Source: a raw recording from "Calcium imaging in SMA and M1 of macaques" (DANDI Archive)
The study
The authors expressed the calcium indicator GCaMP6f by AAV, preferentially in projection neurons, in deep layers of the supplementary motor area (SMA) or primary motor cortex (M1) of four rhesus macaques. They imaged through an implanted gradient-index lens with a head-mounted one-photon miniscope while the awake animals rested or reached to touchscreen targets for reward.

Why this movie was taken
It is one of many recordings made to compare rest with reaching and to examine synchrony and sequences among neurons. It shows SMA of female macaque Q, 5 years old, in a reaching session; reach times are not in the file. GCaMP6f brightens as calcium rises with firing. Left: raw fluorescence, mostly out-of-focus glow. Right: same field as dF/F, band-passed, above each pixel's 25th percentile in this clip, black 0 to white +5.3% (asinh scale). There, active neurons appear as bright spots and fine speckle is noise; tissue movement can outline vessels or steady spots. The clip runs 0 to 59.7 s, 200 frames about 0.3 s apart, each averaging 3 raw frames (10 per second), so fast changes are blurred. The excerpt was placed around one randomly chosen event from the authors' table. Motion and bleaching are uncorrected; scale is not recorded; the view may be rotated or mirrored.

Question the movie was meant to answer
Which neurons in the field change their calcium signal during a reaching session, when, and do any change together or in a repeating order?

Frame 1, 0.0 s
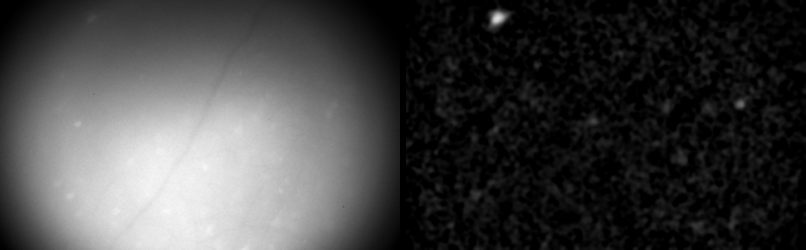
These are projection neurons in the deep layers of a macaque's supplementary motor area, a medial premotor region that, from other work, helps prepare and sequence voluntary movements and sends output to M1, striatum and spinal cord. Each spike opens voltage-gated calcium channels; calcium binds GCaMP6f and raises its fluorescence within roughly a tenth of a second. Pumps and buffers then clear it over several tenths of a second or longer, so the signal is a smoothed report of recent firing. The experiment asks which cells fire during a reaching session, and whether they do so together or in order.

At the start, the population is mostly quiet. One neuron near the edge of the field stands far above its own baseline, so it has probably just fired a burst. A second, on the opposite side of the blood vessel, is modestly raised, and a few fainter patches near it barely exceed the noise. Many other somata are visible in raw fluorescence without a matching dF/F signal: they express the indicator but sit near their resting calcium. The dark line crossing the field is a vessel, whose haemoglobin absorbs light. With reach times missing, the strong transient cannot be tied to a movement, and one frame cannot tell whether it is rising or decaying.

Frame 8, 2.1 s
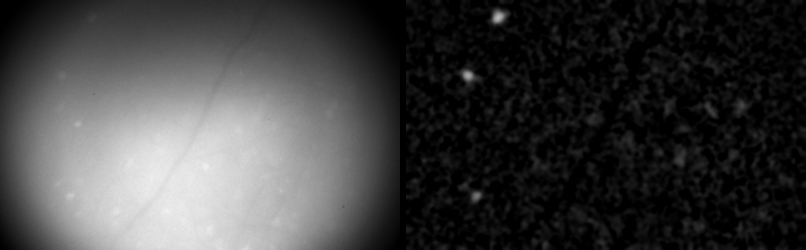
Calcium rises in these neurons one after another, not as a single population burst. A neuron on the same side of the vessel as the edge cell switches on abruptly: it is at baseline at 0.6 s and near its peak by 1.2 s, and its soma now stands out in raw fluorescence too. Such a fast onset fits a burst of spikes opening many calcium channels at once. It has dimmed only slightly by 2.1 s, so it probably kept firing for a while. A third neuron farther along that side climbs more gently from 0.3 s and then holds, suggesting weaker or more spread-out firing.

The edge neuron stays well above baseline but falls smoothly from the first frame, losing about a third of its raw excess by 2.1 s (time constant roughly 4.5 s; the compressed display hides much of this). GCaMP6f clears faster than that after a brief burst, so its firing is probably tapering off rather than held steady. A soma close to the vessel brightens at 0.3 s and is nearly gone by 1.2 s, while the modestly raised neuron across the vessel also fades. One pass through staggered onsets cannot establish a repeating sequence.

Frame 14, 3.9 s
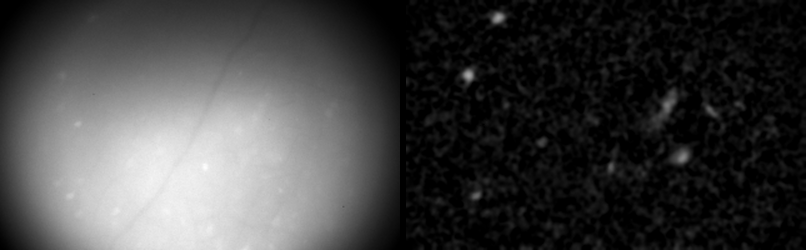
Activity now spreads across the vessel, where two neighbouring sources gain calcium together. A soma that was only faintly raised strengthens from about 3.3 s and is near its peak by 3.6 s, consistent with sparse firing giving way to a burst. Beside it, an elongated source builds from about 3.0 s and lengthens by 3.9 s. It may be a soma with calcium entering its dendrite, or overlapping out-of-focus cells.

On the original side, the second neuron dims slightly until 3.0 s, then recovers at 3.3–3.6 s, probably through renewed firing. The edge neuron declines slowly, while the third fades, so its calcium is being cleared faster than it enters. The overlap across the vessel hints at shared input, but one coincidence cannot show it. A steadily bright soma near the vessel also sharpens in raw fluorescence, so its small dF/F rise could partly reflect tissue movement.

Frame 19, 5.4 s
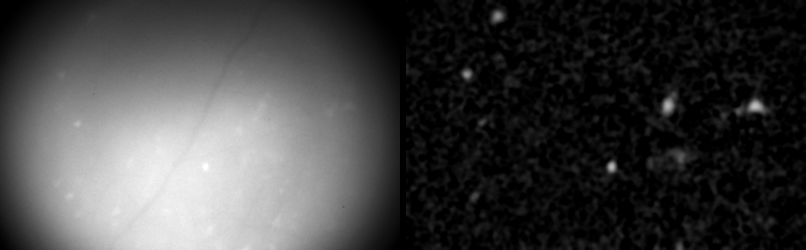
Another neuron joins on the far side of the vessel. It is not above the noise at 4.8 s, rises clearly by 5.1 s and is among the brightest cells by 5.4 s, a fast onset that fits a burst. Faint signal beside its soma may be calcium in a proximal dendrite, or a blurred neighbour.

The two neighbours that rose together now part ways. One dims steadily and becomes diffuse, as clearance outpaces entry. The elongated source instead strengthens into a compact soma by about 4.8 s while its tail fades. This weakens the idea of calcium spreading into a dendrite and favours a focal soma overlapping a separate, blurred source. It also weakens the case for sustained shared drive.

The bright soma near the vessel has also switched on. Its calcium leaves baseline at about 3.6 s, rises steeply until 4.2 s and keeps climbing through 5.4 s, so it is firing; the tissue shifts too little to explain so large and focal a rise. On the original side, the first two neurons keep declining slowly and the third is almost back to baseline.

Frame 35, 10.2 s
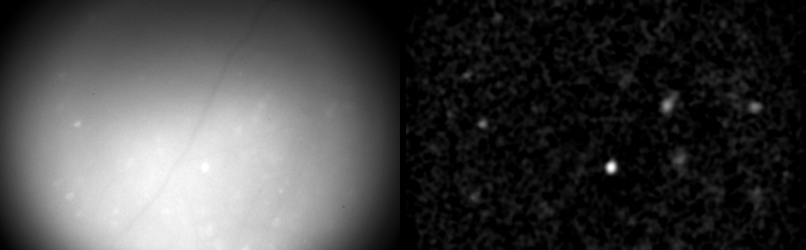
The first wave of activity is winding down while one neuron near the vessel keeps gaining calcium. The edge neuron and the second neuron on its side fade smoothly to near baseline by 10.2 s, and the late joiner across the vessel declines from about 6.3 s. These falls take several seconds, slower than GCaMP6f usually shows after a brief burst, so firing probably tapered off rather than stopping; the compressed display scale also exaggerates the tails. The diffuse source partly recovers at 6.9 s, suggesting a little renewed firing, then fades. Its compact neighbour holds longest and dims only slightly.

The vessel-side soma climbs to become the strongest signal, consistent with sustained or increasing firing. A soma on the original side also emerges gradually from about 7.8 s. Both were already bright in raw fluorescence, so slow tissue or focus drift could contribute, although not every such soma rises. No group onset or repeated order appears.

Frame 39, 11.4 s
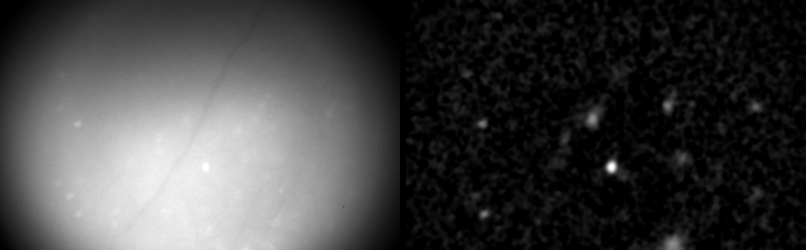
A second round of activity recruits neurons on both sides of the vessel within about a second, the closest to a group onset so far. A diffuse source at the far-side margin of the field begins to rise at 10.5 s. A neuron just across the vessel from the strongest cell is at baseline at 10.5 s, clear at 10.8 s and highest at 11.1 s, a fast rise that fits a burst. It occupies the spot that brightened briefly at 0.3 s, so the same neuron has probably fired twice, about 10 s apart. A smaller soma on its side strengthens to about 11.1 s and holds, and a faint source beside the bursting cell emerges last.

These neurons may share input, perhaps around a reach, but 0.3 s sampling cannot separate a volley from a rapid sequence. Several somata also look crisper in raw fluorescence, so a small focus shift could add to the weaker rises.

The vessel-side soma holds its high calcium, suggesting continued firing, while the compact far-side neuron and the late joiner keep fading. The new input, if shared, therefore did not visibly re-excite those first-wave cells.

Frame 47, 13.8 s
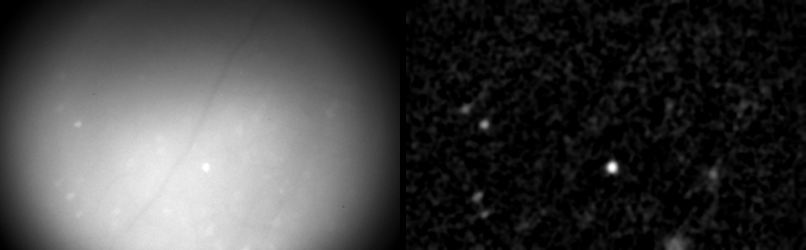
The second round of activity breaks up cell by cell. The neuron just across the vessel from the strongest cell loses its calcium steadily and is lost in the noise by about 13.5 s. This fall of roughly 2 s is faster than those of the first wave and fits a single burst followed by clearance. The diffuse source at the far-side margin holds until about 12.6 s before dimming, so its firing probably lasted longer. If these cells shared an input, it did not set a common duration. The compact far-side neuron and the late joiner are almost back to baseline.

Other neurons take over at staggered times. A far-side source emerges weakly from 12.3 s and persists. On the original side, one soma strengthens gradually as its close neighbour dims, and another appears at about 13.5 s beside a steadily active soma. Some of these original-side changes are small enough for tissue movement to contribute. The vessel-side soma stays high, consistent with sustained firing.

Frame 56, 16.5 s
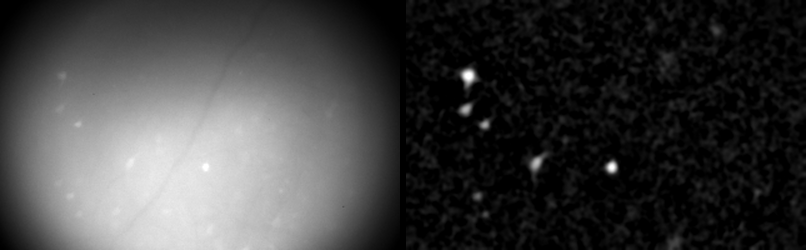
Neurons on the original side of the vessel gain calcium within about a second, and one of them is firing again rather than for the first time. The top member of a cluster near the field's margin sits exactly where the second neuron of the first wave switched on at 0.9 s. It is at baseline at 14.4 s, faint at 14.7 s and among the brightest cells by 15.6 s, then keeps climbing, so firing probably outlasted the initial burst. A soma nearer the vessel emerges at 14.7–15.0 s but rises more slowly, suggesting weaker or more spread-out spiking. Both also stand out in raw fluorescence. Between them, the neuron that appeared around 13.5 s steps up at 14.7 s and holds.

Their close onsets hint at shared input, but the cluster's third cell dims slightly, arguing against uniform drive or a common focus shift. Short extensions from some somata may be calcium in proximal dendrites, or blurred neighbours.

Far-side sources fade, as does the lower pair on the original side, while the vessel-side soma stays high. The edge neuron, which led this cell in the first wave, stays silent, so the cell recurs without the earlier order.

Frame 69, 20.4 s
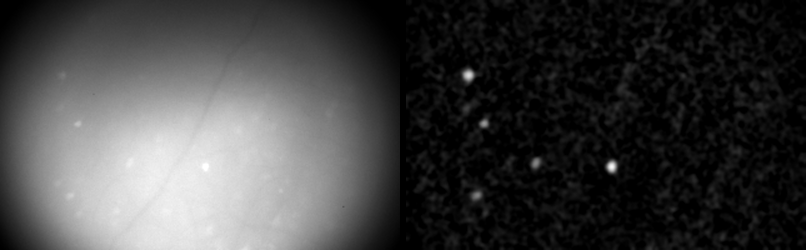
The margin-side group is losing calcium with no new cell recruited, and each neuron follows its own course. The cluster's top neuron declines slowly but stays bright at 20.4 s, so its firing probably tapered rather than stopped. The middle one, which stepped up at 14.7 s, fades steadily almost into the noise, as clearance outpaces entry. Their steadily active neighbour dims only slightly. The similar onsets therefore did not lead to a shared duration, which argues against one common drive throughout.

The soma nearer the vessel dips by 17.1 s, partly recovers by 18.6 s, then falls, suggesting a little renewed firing. Its thin extensions shrink before the soma does, and one faintly returns during the recovery. That fits proximal dendrites, whose small volume clears calcium quickly, though dim edges simply dropping below the noise would look similar.

In the lower pair, one soma strengthens modestly by 20.4 s while its neighbour disappears, so their activity remains separate. The vessel-side soma holds its high calcium, and the far side stays quiet.

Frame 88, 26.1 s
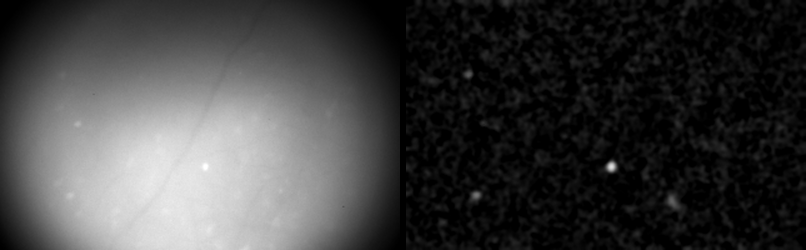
Firing briefly renews around 20.7–22.2 s, then most of the margin-side group falls quiet. It opens with the neuron just across the vessel from the strongest cell, which jumps from the noise at 20.4 s to a clear peak at 20.7–21.0 s and decays over about 3 s. This is its third burst at the same spot, after 0.3 s and 11.1 s, so the bursts come about 10 s apart; three are too few to prove a rhythm. A faint line leads away from it beside the vessel for two frames, either its apical dendrite or a vessel edge. The soma nearer the vessel follows, climbing to a peak at 22.2 s and sinking into the noise by about 25.2 s, fitting a new burst followed by clearance.

A diffuse patch on the original side, another beside the steadily active soma and a far-side margin source at 22.2 s are weak or gone by 23.4 s. This loose coincidence may reflect shared input to deeper, out-of-focus cells.

The cluster's top neuron declines throughout, and its steadily active neighbour fades nearly to baseline while still visible in raw fluorescence. The lower-pair soma dips and recovers. By 26.1 s a diffuse far-side source has newly risen, while the vessel-side soma remains high. One neuron thus recurs, but no order among cells clearly repeats.

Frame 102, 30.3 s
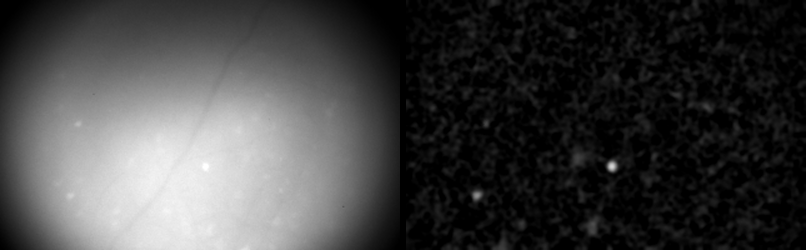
The far-side source completes a brief transient while the wider population stays quiet. Its calcium peaks around 26.7 s, falls clearly by 27.6 s and is almost in the noise by about 28.5 s, which fits a short burst followed by clearance. Its broad, blurred outline suggests an out-of-focus neuron or several overlapping cells.

The lower-pair soma is the one cell that gains calcium. It has been climbing since about 24.5 s, reaches its strongest level at about 28.5 s and then eases, a slow build that fits gradually increasing firing rather than a single burst. The vessel-side soma stays high but is well below its earlier peak, so its firing has probably begun to weaken.

In the margin-side cluster, the top neuron finally returns to baseline by about 28.8 s. Its neighbour, which had faded earlier but stayed visible in raw fluorescence, weakly recovers from 28.2 to 29.7 s and then dims, so any renewed firing was slight and tissue movement could explain it.

By 30.3 s, diffuse patches emerge beside the vessel and toward the nearby field edge, one already faint at 29.7 s. They may mark shared input to deeper cells, but the patch lying along the vessel could come from movement. No compact soma joins them yet.

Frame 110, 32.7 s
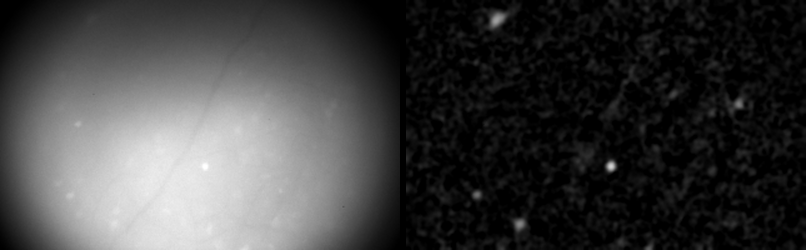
Neurons on both sides of the vessel gain calcium within about a second, ending the lull. A soma on the original side, close to the vessel near the field edge, leads: it is near baseline at 31.2 s, clear at 31.5 s and near its peak by 31.8 s, fitting a burst. At 31.8 s a soma at the opposite margin of that side and a small one on the far side emerge in the same frame. Both are much stronger by 32.4 s and still high at 32.7 s, so firing probably continues. They sit where the edge neuron and its modestly raised far-side partner were active at 0.0 s, so the same two cells have probably fired together again.

This repeated pairing fits shared input, though two coincidences could arise by chance.

A short elongated far-side signal also switches on at 30.6 s. It lies on a capillary segment that is dark in raw fluorescence, and neighbouring segments darken at the same moment, so red cells have probably left one branch for another; it is not a neuron.

The earlier diffuse patches do not develop into a focal response: the edge one disappears by 31.2 s and the vessel-side one wanes after 31.8 s. Faint vessel outlines at 32.7 s accompany a small tissue shift, too slight to explain the strong, focal somata. The lower-pair soma dims while the vessel-side soma stays high.

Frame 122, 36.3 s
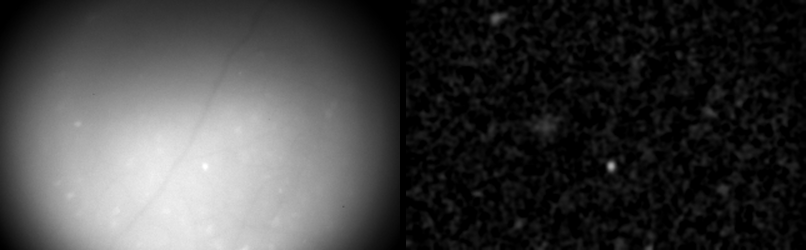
The neurons recruited at 31.5–32.4 s lose their calcium at different rates, so their near-common onset again does not set a common duration. The leader, close to the vessel near the field edge, peaks at 32.1 s, falls from 32.4 s and is almost in the noise by 36.3 s, fitting a burst followed by clearance. The edge neuron at the opposite margin peaks at about 33 s and declines gradually, still clear at 36.3 s, so its firing probably tapered. On the far side, a second soma appears right beside the small source from 33.3 s, so the pair looks like one irregular, elongated patch; both fade by about 36 s. The lower-pair soma also sinks into the noise.

A band along the vessel strengthens until about 34.5 s, then disappears. It follows the vessel itself and begins with a sideways tissue shift, so movement, perhaps with a change in vessel width or blood absorption, explains it better than spiking.

The vessel-side soma stays well above baseline but keeps dimming gradually. Meanwhile, a diffuse source emerges on the original side at 35.7 s and persists, probably one or more out-of-focus neurons.

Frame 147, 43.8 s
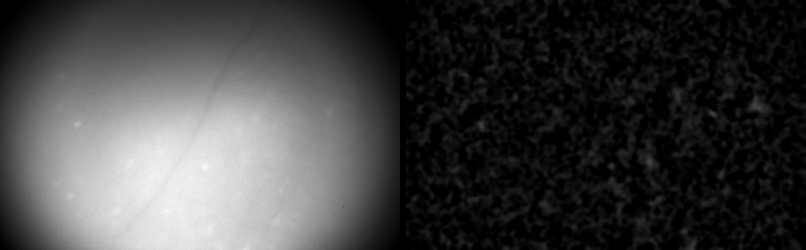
The longest-active neuron is now falling quiet. Calcium in the vessel-side soma has been ebbing for many seconds and drops further from 37.5 s, until it is barely above the noise in dF/F by 43.8 s. The compressed scale makes this last stretch look abrupt; raw fluorescence shows a gradual fall that began by about 33 s and has lost over half its excess by about 41 s. That is far longer than GCaMP6f needs to report clearance after a burst, so its firing probably tapered off. A shared focus drift is unlikely, because other somata follow different time courses.

One neuron fires again: the second neuron of the first wave, also the cluster's top cell at 15–16 s, jumps from the noise to a small peak at 37.8–38.1 s and decays within about 2 s, a weaker third burst. The edge neuron lingers to about 38.7 s, then fades. The diffuse original-side source is weak by 37.5 s. A far-side soma beside the fading neuron is clear at 40.2 s, weaker at 41.4 s and gone by 42.6 s, fitting a short burst. The elongated far-side signal on the capillary persists, as expected for altered blood flow.

The vessel outline at 38.7 s coincides with a small tissue shift. Weak far-side patches at 43.8 s may be out-of-focus activity; one lies at the late joiner of the first wave, so that cell may have fired weakly.

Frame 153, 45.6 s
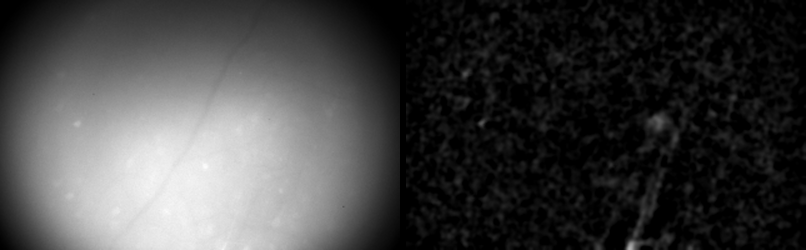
A broad far-side neuron and a long process beside it gain signal almost together after a quiet spell. The weak far-side patches seen at 43.8 s have faded by 45.0 s. By 45.3 s a rounded source stands clear and it holds at 45.6 s, a fast onset that fits a burst; its blurred outline suggests a soma slightly out of focus.

The process starts at the nearby field edge, where it is faint at 45.0 s and strong by 45.6 s, and runs straight past that soma. It is most likely the apical dendrite of a deep-layer projection neuron lying beyond the edge, filled with calcium by back-propagating spikes or dendritic electrogenesis; its two strands suggest a second, parallel dendrite. Its path follows no dark vessel in raw fluorescence, the main vessel is not outlined and the tissue barely shifts, all of which argue against blood or movement. In other recordings from this animal, similar straight processes join a firing soma and brighten with it, and in mouse layer 5, apical signals are tightly coupled to the soma (PMC6974354). It passes beside the rounded soma without a clear join, so it probably belongs to another cell.

The formerly sustained vessel-side neuron does not reactivate.

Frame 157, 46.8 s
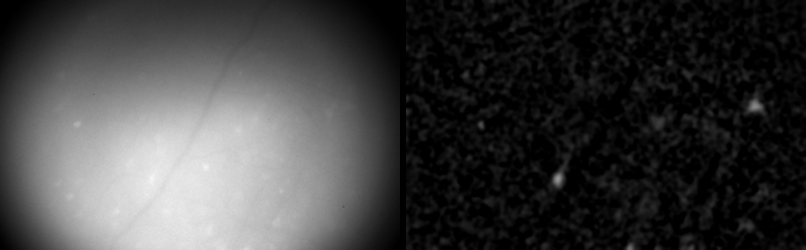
Two well-separated neurons fire as the broad far-side neuron quiets. A soma on the original side, close to the vessel, is clear by 46.2 s and stronger at 46.8 s, also standing out in raw fluorescence, so firing probably built over several tenths of a second. It lies well apart along the vessel from the cell that burst at 0.3, 11.1 and 20.7 s, so it is a different neuron. Its thin extension may be a proximal dendrite, though it runs roughly along the vessel. The other neuron, at the far-side margin, jumps from noise to bright between 46.5 and 46.8 s, as expected for an abrupt burst. It is the late joiner of the first wave, firing strongly again after about 40 s. Its tapered soma suggests a pyramidal cell, and its later onset argues against one synchronous volley.

The broad neuron dims gradually, as clearance overtakes entry. The long process peaks at 45.6–45.9 s and fades from its far part first; its base at the field edge rises until 45.9 s and then decays over about a second. A fast rise, a slower decay and a brighter, longer-lasting base fit a dendritic calcium transient better than a vessel edge. A short, straight bar nearby lies on a capillary and probably reports blood.

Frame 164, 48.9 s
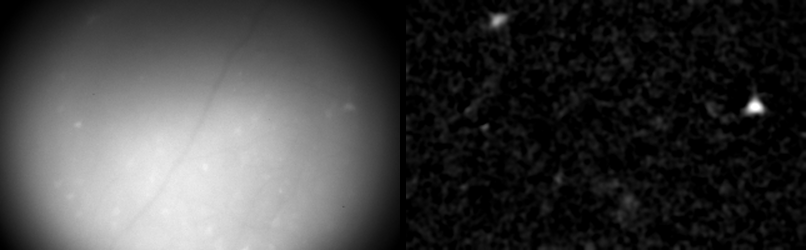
Firing becomes concentrated in the tapered far-side margin neuron. Its calcium climbs steeply until about 47.4 s, then stays high through 48.9 s, with the soma also standing out in raw fluorescence. A brief burst would have begun to decay, so spiking probably continues, although the compressed display could hide small changes. Its triangular soma now shows a short process from its apex and faint extensions at its base. These strengthen the pyramidal reading and suggest calcium in proximal apical and basal dendrites.

The soma near the vessel loses its calcium over about 2 s and is weak by 48.9 s, fitting a burst followed by clearance. Its thin extension vanishes first, as either a small dendrite or a dim edge would.

At the original-side margin, the edge neuron that was active at the start and again at 31.8 s fires for a third time. It is clear at 47.7–48.0 s and strengthens until 48.6–48.9 s, about a second after the pyramidal cell. In the first wave the edge neuron was already active when the pyramidal cell joined at 5.1 s, so the same two cells recur in the opposite order.

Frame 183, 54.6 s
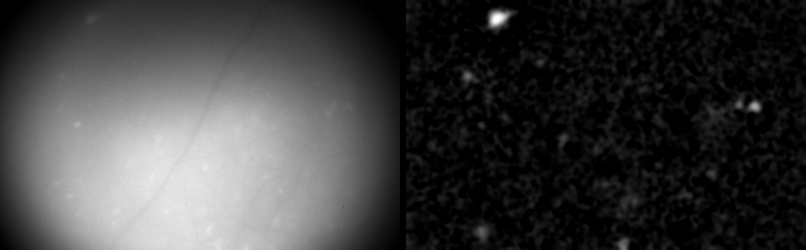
Firing shifts from the pyramidal far-side neuron to the edge neuron at the original-side margin. The pyramidal soma stays bright until about 51.6 s, then dims steadily but remains above baseline at 54.6 s, so its spiking probably tapered off. Its basal extensions shrink first and its apical process is lost by 52.8 s, before the soma. This fits proximal dendrites clearing calcium faster than the larger soma, though their dimmer signal would also reach the noise sooner.

The edge neuron dips until 51.0 s, steps up at 51.6 s and again from 53.4 s, and is near its strongest level of the minute at 54.6 s. It also becomes clearer in raw fluorescence, so further, stronger bouts of firing are likely.

Other sources join late. One at the far-side edge builds from about 52.8 s, and a small one beside the pyramidal soma is visible from about 53.4 s. The small one sits where the edge neuron's partner rose at 0.0 and 31.8 s, so these two are active together for a third time. The soma that fired near the vessel at 46.8 s bursts weakly at 52.2 s. On the original side, a weak source rises from 53.7 s and the second neuron of the first wave fires again, abruptly at 54.6 s. Some of these cells may share input, but no earlier order clearly repeats.

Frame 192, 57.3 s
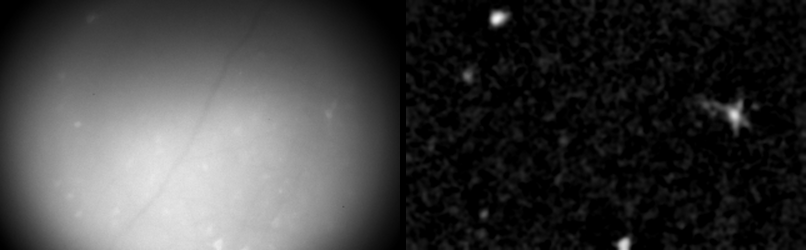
A second dendrite-bearing neuron activates beside the fading pyramidal cell. Its soma is first distinct at 55.8 s and strengthens through 57.3 s, becoming clearer in raw fluorescence too, so sustained or accelerating firing is more likely than one abrupt burst. It lies where a weaker soma appeared at 33.3–34.8 s, so this cell has probably fired before. Short arms and a longer, irregular process emerge around it, probably proximal dendrites with calcium entering through voltage-gated channels as spikes invade them, though the long process could include overlapping neurites.

The small source seen since about 53.4 s now merges with one arm. It was also active alone at 0.0 s, with no soma response here, and it preceded this soma at 31.8 s; raw fluorescence shows a compact spot there even at rest. It is therefore more likely a separate small cell than this neuron's dendrite. The pyramidal soma meanwhile sinks almost to the noise, so its neighbour does not share its time course.

The far-side edge neuron steps up to a peak at 56.4 s and then eases, probably after a further burst. The original-side edge neuron stays high, dimming slightly. The first wave's second neuron peaks at 54.9 s and decays, its weaker companion fades, and another small soma low on that side gains calcium slowly. Activity again passes between cells, without a repeated order.

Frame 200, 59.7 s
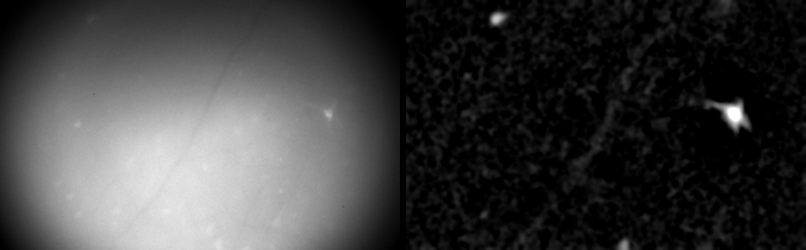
Activity narrows onto the dendrite-bearing far-side neuron, whose calcium keeps climbing while most other active cells decline. Its dF/F signal saturates the display from about 58 s, but its raw fluorescence still rises to the last frame, so sustained or accelerating firing is likely. Short arms stay attached to it, supporting calcium in proximal dendrites. The longer process splits into two strands at 57.6 s, then becomes one tapered arm whose far end weakens. Distal calcium may clear sooner, but overlapping neurites or the filter's dark surround could also explain this.

The original-side edge neuron dims slowly, the first wave's second neuron keeps decaying and the far-side edge neuron fades, as clearance outpaces calcium entry. A small soma low on the original side rises to a peak near 58.8 s and then falls. A band along the vessel emerges from 58.5 s while the tissue barely shifts, so a change in vessel width or blood absorption explains it better than spiking.

Across this minute the same few neurons fire repeatedly: the edge neuron in three periods, the second neuron in four and the pyramidal cell in two strong ones. Some start close together, but their durations differ and their order changes from one round to the next.

